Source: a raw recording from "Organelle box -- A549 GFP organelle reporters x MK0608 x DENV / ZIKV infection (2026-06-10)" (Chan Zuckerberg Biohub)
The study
Live human A549 lung adenocarcinoma cells carry one GFP organelle marker and one mCherry virus reporter. Wells are uninfected or infected with dengue or Zika virus, and get MK-0608, which blocks viral genome replication, or its solvent DMSO.

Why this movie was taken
It is one field of well 08, uninfected with DMSO, the control for the drug and infection arms; nobody chose it for what it shows. Top left: GFP-TOMM20 (mitochondrial outer membrane), a maximum projection that may miss part of the cells' depth. Top right: label-free phase, one plane. Bottom left: mCherry pAL40, a dengue infection sensor; from general knowledge, not the record, such sensors are anchored in the endoplasmic reticulum and move into the nucleus when viral protease cuts them. Bottom right: merge, GFP green, mCherry magenta. Spinning-disk confocal, 0.352 µm per pixel in the caption; fluorescence is reduced in size, gamma 0.7, fixed contrast, and bright parts can saturate. Only four frames, at 0, 6, 12 and 18 h after the first; cells can move, divide or detach unseen between them. Bleaching, drift and focus are uncorrected. Fields of one well may overlap and are not independent replicates.

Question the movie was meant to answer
Without virus or drug, what do the mitochondria, the sensor signal and the cells look like over 18 h, and does anything change?

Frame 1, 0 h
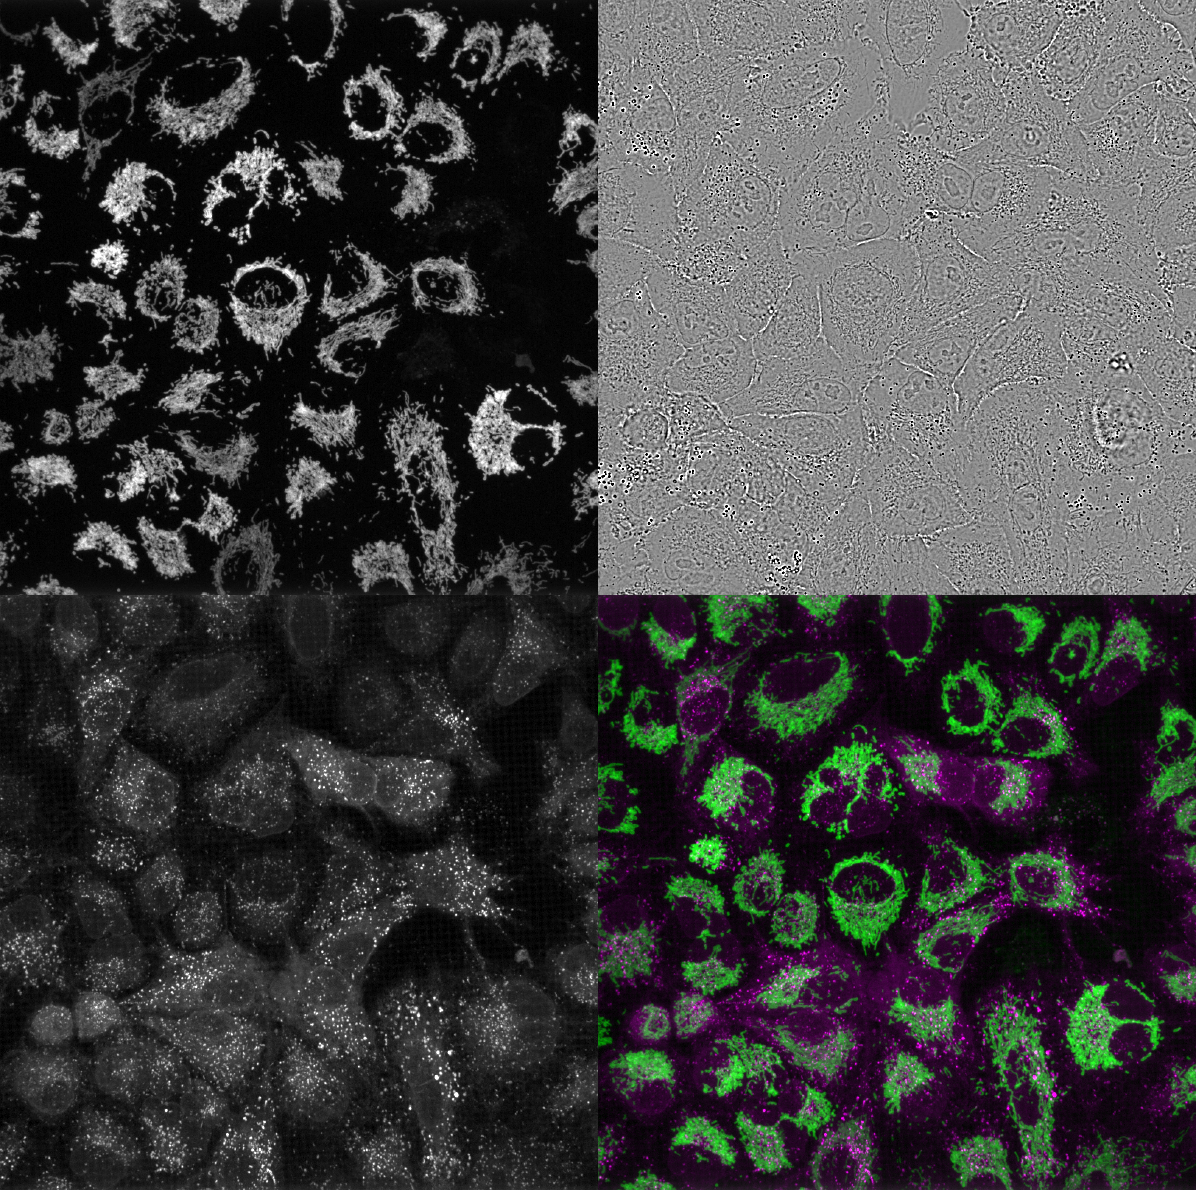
These A549 cells form a nearly continuous epithelial sheet, and most are spread, in interphase and apparently healthy: phase shows flat cells with nucleoli and refractile granules, possibly lipid droplets or lamellar bodies. Mitochondria make ATP and carry antiviral signalling on their outer membrane, and they constantly fuse, divide and travel along microtubules. GFP-TOMM20 outlines them as dense threads and short rods around the dark nuclei, often massed on one side, with a few reaching the periphery. This looks like an ordinary mixed network, without wholesale fragmentation.

The sensor should stay on ER membrane until a dengue protease cuts it, and no virus is present here. Yet pAL40 already shows a cytoplasmic haze, many perinuclear puncta and faint signal over some nuclei. The puncta may be lysosomes holding acid-resistant mCherry, or sensor aggregates; either way, this is the uninfected baseline against which nuclear entry must be judged.

Expression differs between cells: some spread cells on the right carry almost no TOMM20 or sensor signal, so the population is mixed. Two sensor-bright neighbours have adjacent nuclei and mitochondria massed on opposite outer sides, perhaps recent sisters. The coming frames test whether DMSO, growth and imaging alone alter this state.

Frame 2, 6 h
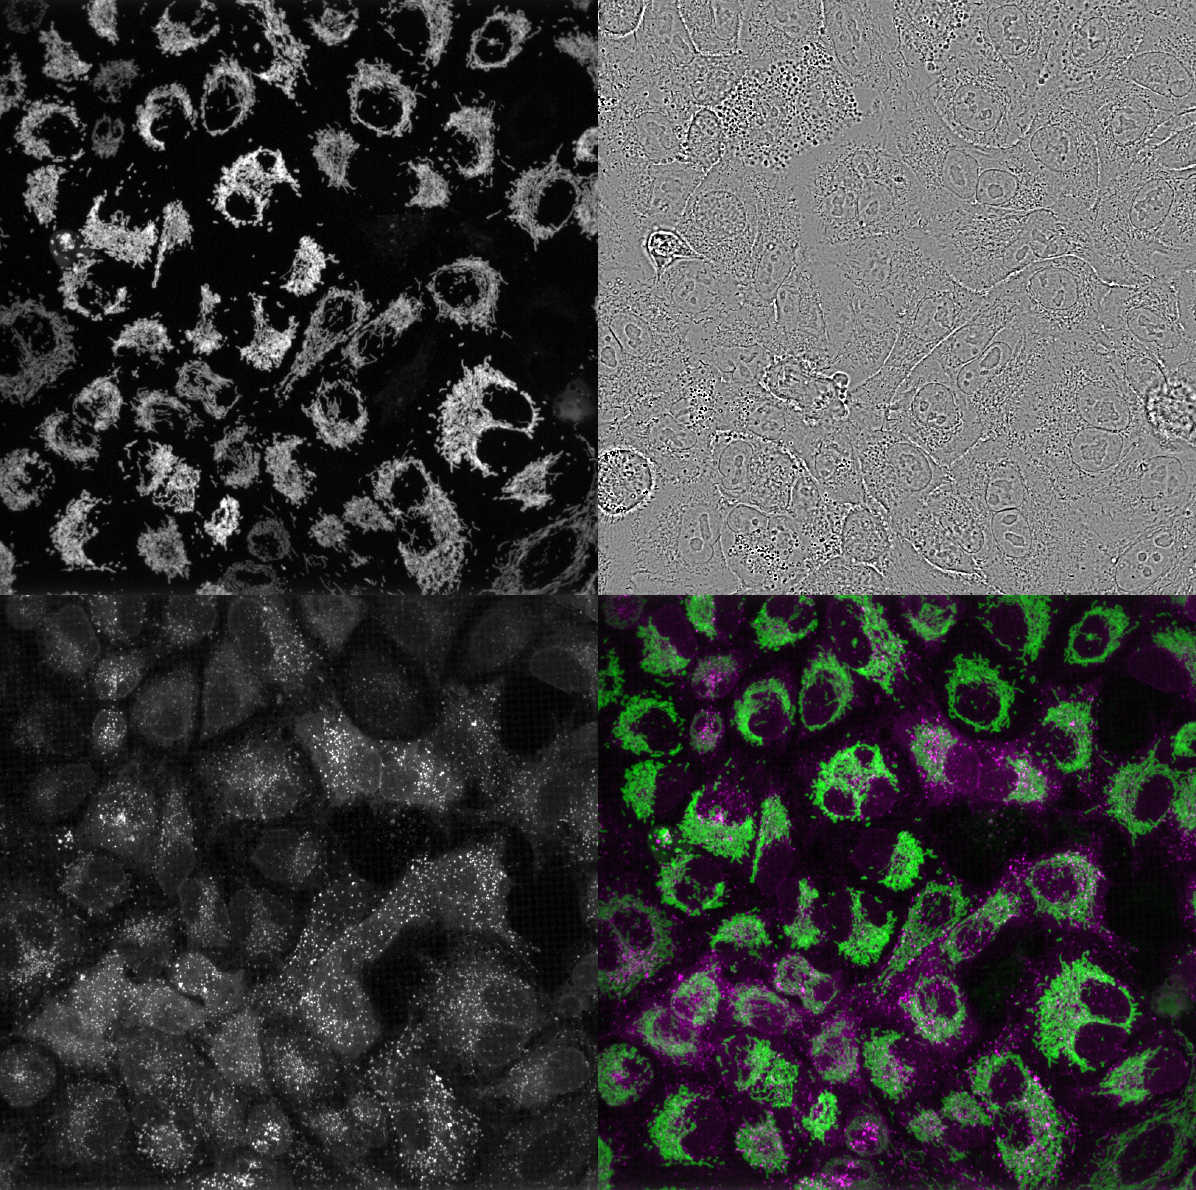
Over these 6 h the sheet stays alive, motile and apparently growing: somewhat more TOMM20-positive cells fill the field, while most keep ordinary mitochondria. TOMM20 still outlines dense perinuclear threads and short rods without general fragmentation. Two neighbours near the centre now have mitochondria aligned along their long axes, probably following microtubules as the cells elongate. Two small, rounded, sensor-bright neighbours low on the left at 0 h have given way to two larger, flat cells with wider mitochondrial rings; they may be daughters respreading after a division before filming.

One small cell on the left has shrunk and become refractile. Its TOMM20 signal is reduced to a few bright clumps in diffuse haze, which suggests dying, probably by apoptosis, though the cause is unknown. A second refractile cell, at the right edge, has only smooth TOMM20 haze pitted with dark vacuoles and no separate mitochondria, so it too is probably dying or dead. A large round cell at the left edge, about 20 µm across with scattered discrete mitochondria, may instead be entering mitosis; no chromosome marker tests this.

The large TOMM20-bright cell on the right wraps mitochondria around two nuclei, each with nucleoli in phase, so it is probably binucleate rather than mid-division. The sensor-bright pair also keeps its nuclei adjacent, but each has its own mitochondrial mass on the outer side, which leans toward two cells; one binucleate cell is not excluded.

pAL40 remains cytoplasmic haze and puncta, without a clear population-wide shift into nuclei, as expected without viral protease.

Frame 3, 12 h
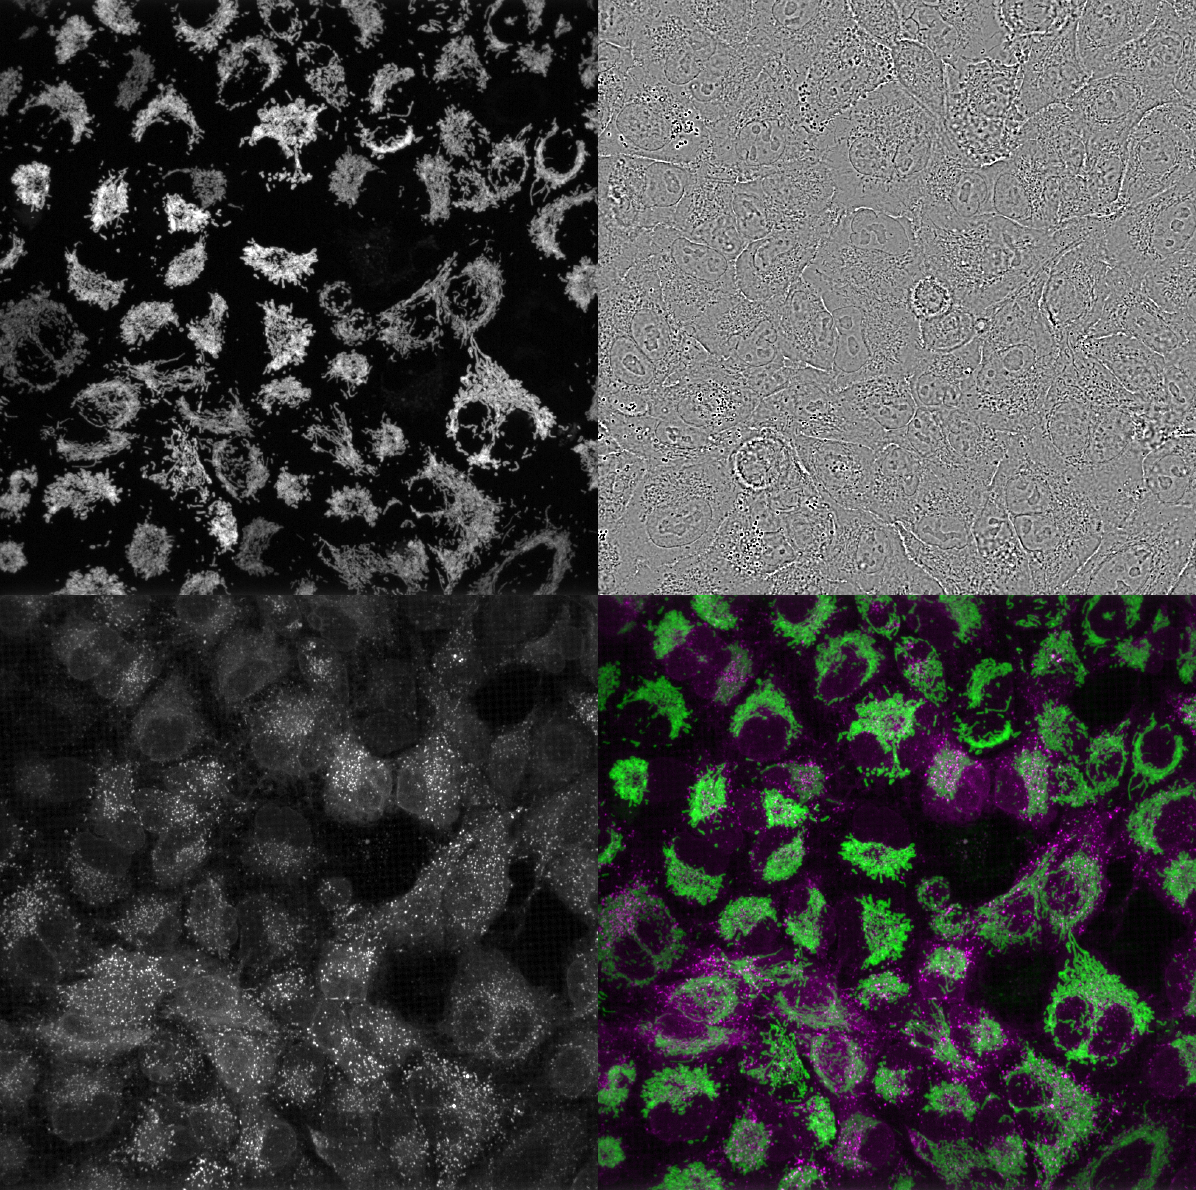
The uninfected sheet keeps rearranging, grows denser and remains largely healthy: most cells are still spread, with TOMM20-positive threads and short rods and no general fragmentation. The shrunken cell on the left is gone from its earlier position. A faint TOMM20 haze and a small refractile fragment lie about 15 µm away, under and beside a neighbour, so it may have broken up and been partly engulfed rather than simply detached. The hazy, vacuolated cell at the right edge has likewise gone, leaving refractile debris.

The large TOMM20-bright cell on the right still has two round nuclear spaces, strengthening the binucleate reading. Its mitochondria have shifted from one flank to a mass beside both nuclei, tapering into a bundle of threads toward its neighbour. Motors probably carried them along microtubules as the cell changed shape. It is not alone: the bright cell above the centre shows two touching nuclei in phase, and a large TOMM20-dim cell at the left edge has two nuclei with mitochondria threaded between them.

The sensor-bright pair now shows a dark gap between two rounded bodies, which favours two adjoining cells over one binucleate cell. A small round cell near the centre, about 14 µm across, has a ring of discrete mitochondria, unlike the earlier dying cell, and touches another small cell of similar TOMM20 brightness; the two may be recent daughters, or the round one may be loosening. A larger refractile round cell, about 20 µm across, stands low on the left and may be mitotic or detaching.

pAL40 stays hazy and punctate, without a population-wide shift into nuclei, and cells almost lacking TOMM20 persist.

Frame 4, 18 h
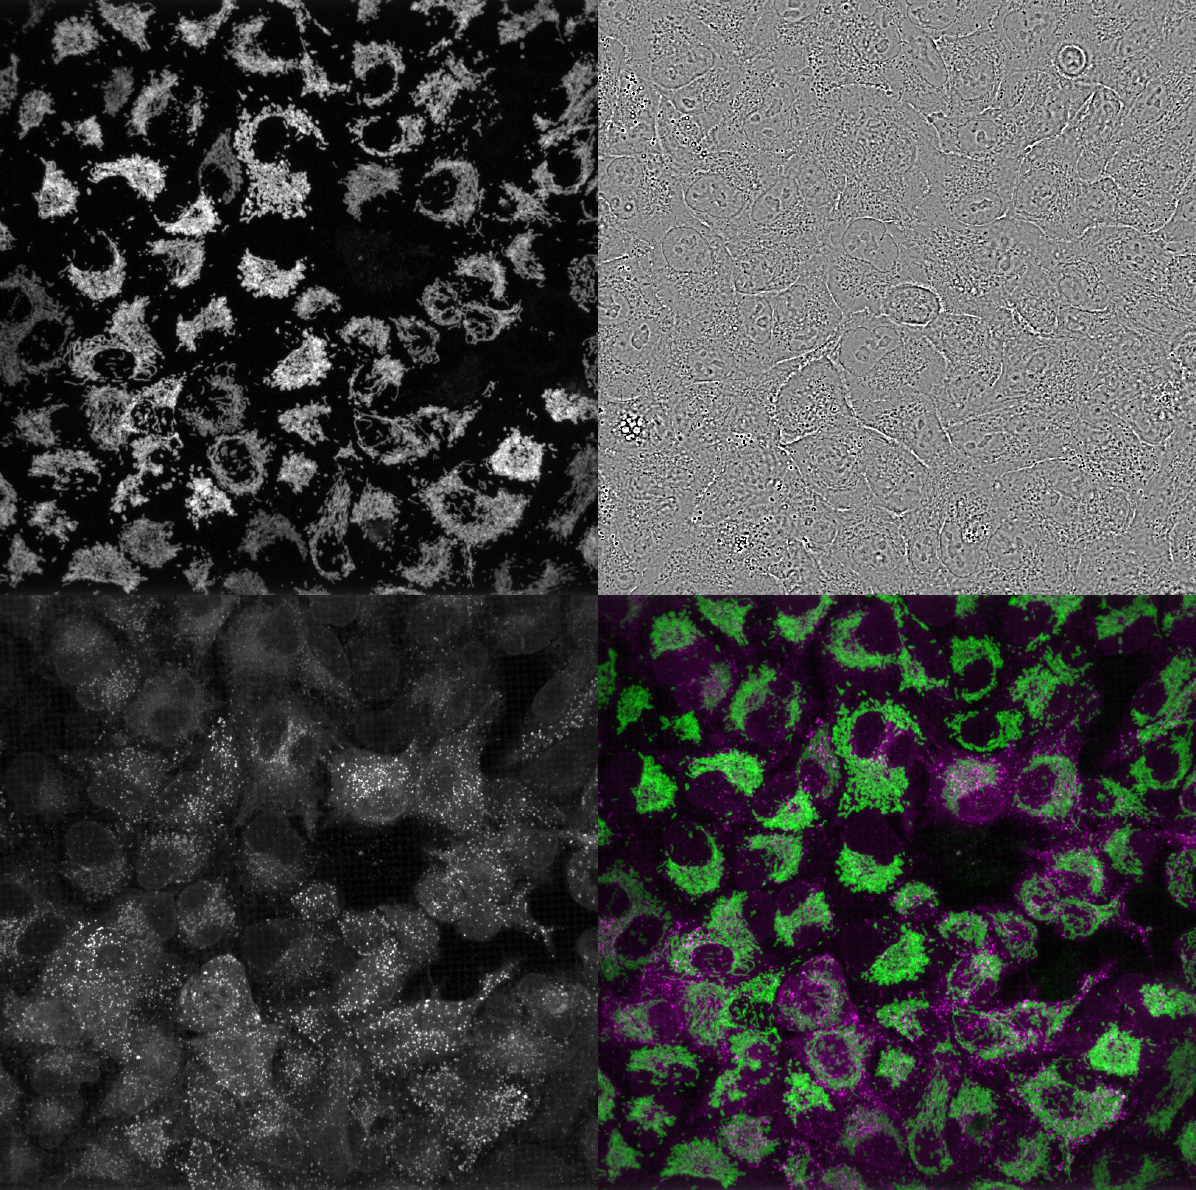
The uninfected sheet survives and has become clearly denser: TOMM20-positive cells are roughly a quarter more numerous than at 0 h, many are smaller, mitochondria cover about 30% of the field instead of 24%, and the smooth, thinly covered patches between cells have filled. Division, cells moving in, or both could do this; no division was caught.

Mitochondria are only slightly stubbier overall. About 41% of isolated mitochondria are nearly round, against 33% at 0 h and 38% at 12 h, so this is a small, gradual drift rather than a new event, and long threads persist in many cells on both sides of the field. The clearest case is the large cell above the centre, probably the same binucleate cell seen there before: its sensor signal still leaves two nuclear gaps, and its already short mitochondria are now packed as thick, nearly round bodies. More fission than fusion, swelling, crowding or focus could explain it.

The sensor-bright pair has separated further, its nuclei now about 20 µm apart instead of about 14, and the right cell's mitochondria encircle its own nucleus. If these are the same cells, as position and brightness suggest, they are two cells. The small round cell is no longer there; a flatter oval cell nearby may be it respreading. The TOMM20-bright binucleate cell on the right can no longer be traced with confidence.

pAL40 remains hazy and punctate, with a few brighter cells but no population-wide nuclear shift.

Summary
A549 cells keep mitochondria supplied and positioned by fusion, fission and transport along microtubules, while the dengue sensor should stay on ER membrane unless viral protease cuts it. At 0 h the cells form a nearly continuous sheet, with TOMM20-positive threads and rods around nuclei and pAL40 as cytoplasmic haze and puncta. The sheet then grows denser at every step: by 18 h TOMM20-positive cells are roughly a quarter more numerous and mitochondria cover about 30% of the field instead of 24%. By 6 h cells have shifted, some have elongated with aligned mitochondria, and two rounded sensor-bright neighbours have flattened. One shrunken cell with clumped TOMM20 and one vacuolated cell with only TOMM20 haze are probably dying; by 12 h both are gone, leaving faint remnants or debris. A TOMM20-bright binucleate cell moves its mitochondria from one flank to a tapering mass by 12 h and is not traceable at 18 h. A sensor-bright pair gradually separates, each cell having its own mitochondria. Mitochondria become slightly stubbier from 12 to 18 h, most clearly in another binucleate cell, while many cells keep threads. Rounded cells appear, but no division is directly seen.

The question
The movie answers this partly. Without virus or drug, most cells remain spread and alive, mitochondria stay mixed and mostly perinuclear, and pAL40 stays hazy and punctate without a population-wide nuclear shift (all four frames). Two dengue-infected DMSO fields show what a real shift looks like: more than 20 evenly filled nuclei at 6 h and over 40 at 18 h, against at most a few small smooth patches here. This fits a published ER-anchored reporter that entered nuclei in dengue-infected but not mock cells (PMC9640912). Things do change: the sheet densifies, cells rearrange, two probably die by 6 h, and the share of nearly round isolated mitochondria rises from 33% to 41%. Two other fields of the same well show a similar small rise and denser sheets, though fields may overlap. Stubby mitochondria or death alone is therefore not evidence of infection. Weak signal over nuclei may be cytoplasm above or below, so the sensor baseline is not zero. Overall TOMM20 and sensor signal do not fall, so bleaching is not prominent, but focus could affect the 18 h shapes. Four frames from one field cannot give rates of division, death or fission, and there is no solvent-free control for DMSO.

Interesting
1. Binucleate cells: the TOMM20-bright cell has two nuclear spaces at 0, 6 and 12 h; another above the centre has at least two nuclei from 0 to 12 h and two sensor gaps at 18 h, and a TOMM20-dim cell at the left edge has two by 12 h. Failed cytokinesis or cell fusion could cause this. Fairly sure for all three, less sure of identity at 18 h. Test with DNA and membrane labels and 10-minute imaging. It matters because one of them becomes the stubbiest cell.

2. Refractile granules: phase shows many at 0 h, most at 6 h including one heavily loaded cell, and about a fifth fewer than at the start by 18 h. Cells may consume lipid droplets or secrete lamellar bodies, which A549 cells make mainly in long-term culture (PMC5085087); movement of loaded cells or focus could also explain it, and one other field of the well shows hardly any decline. Low confidence. Test with lipid-droplet and lamellar-body dyes and z-stacks. It matters because dengue also depletes lipid droplets in other work (PMC3185800).

3. Cells almost lacking both reporters: dark gaps in TOMM20 and pAL40 contain cells in phase, in every frame, some with very faint TOMM20. Such cells may have silenced or never received the constructs, and would be missed as sensor-negative. Fairly sure they exist, unsure why. Test by sorting and genomic PCR for both constructs.

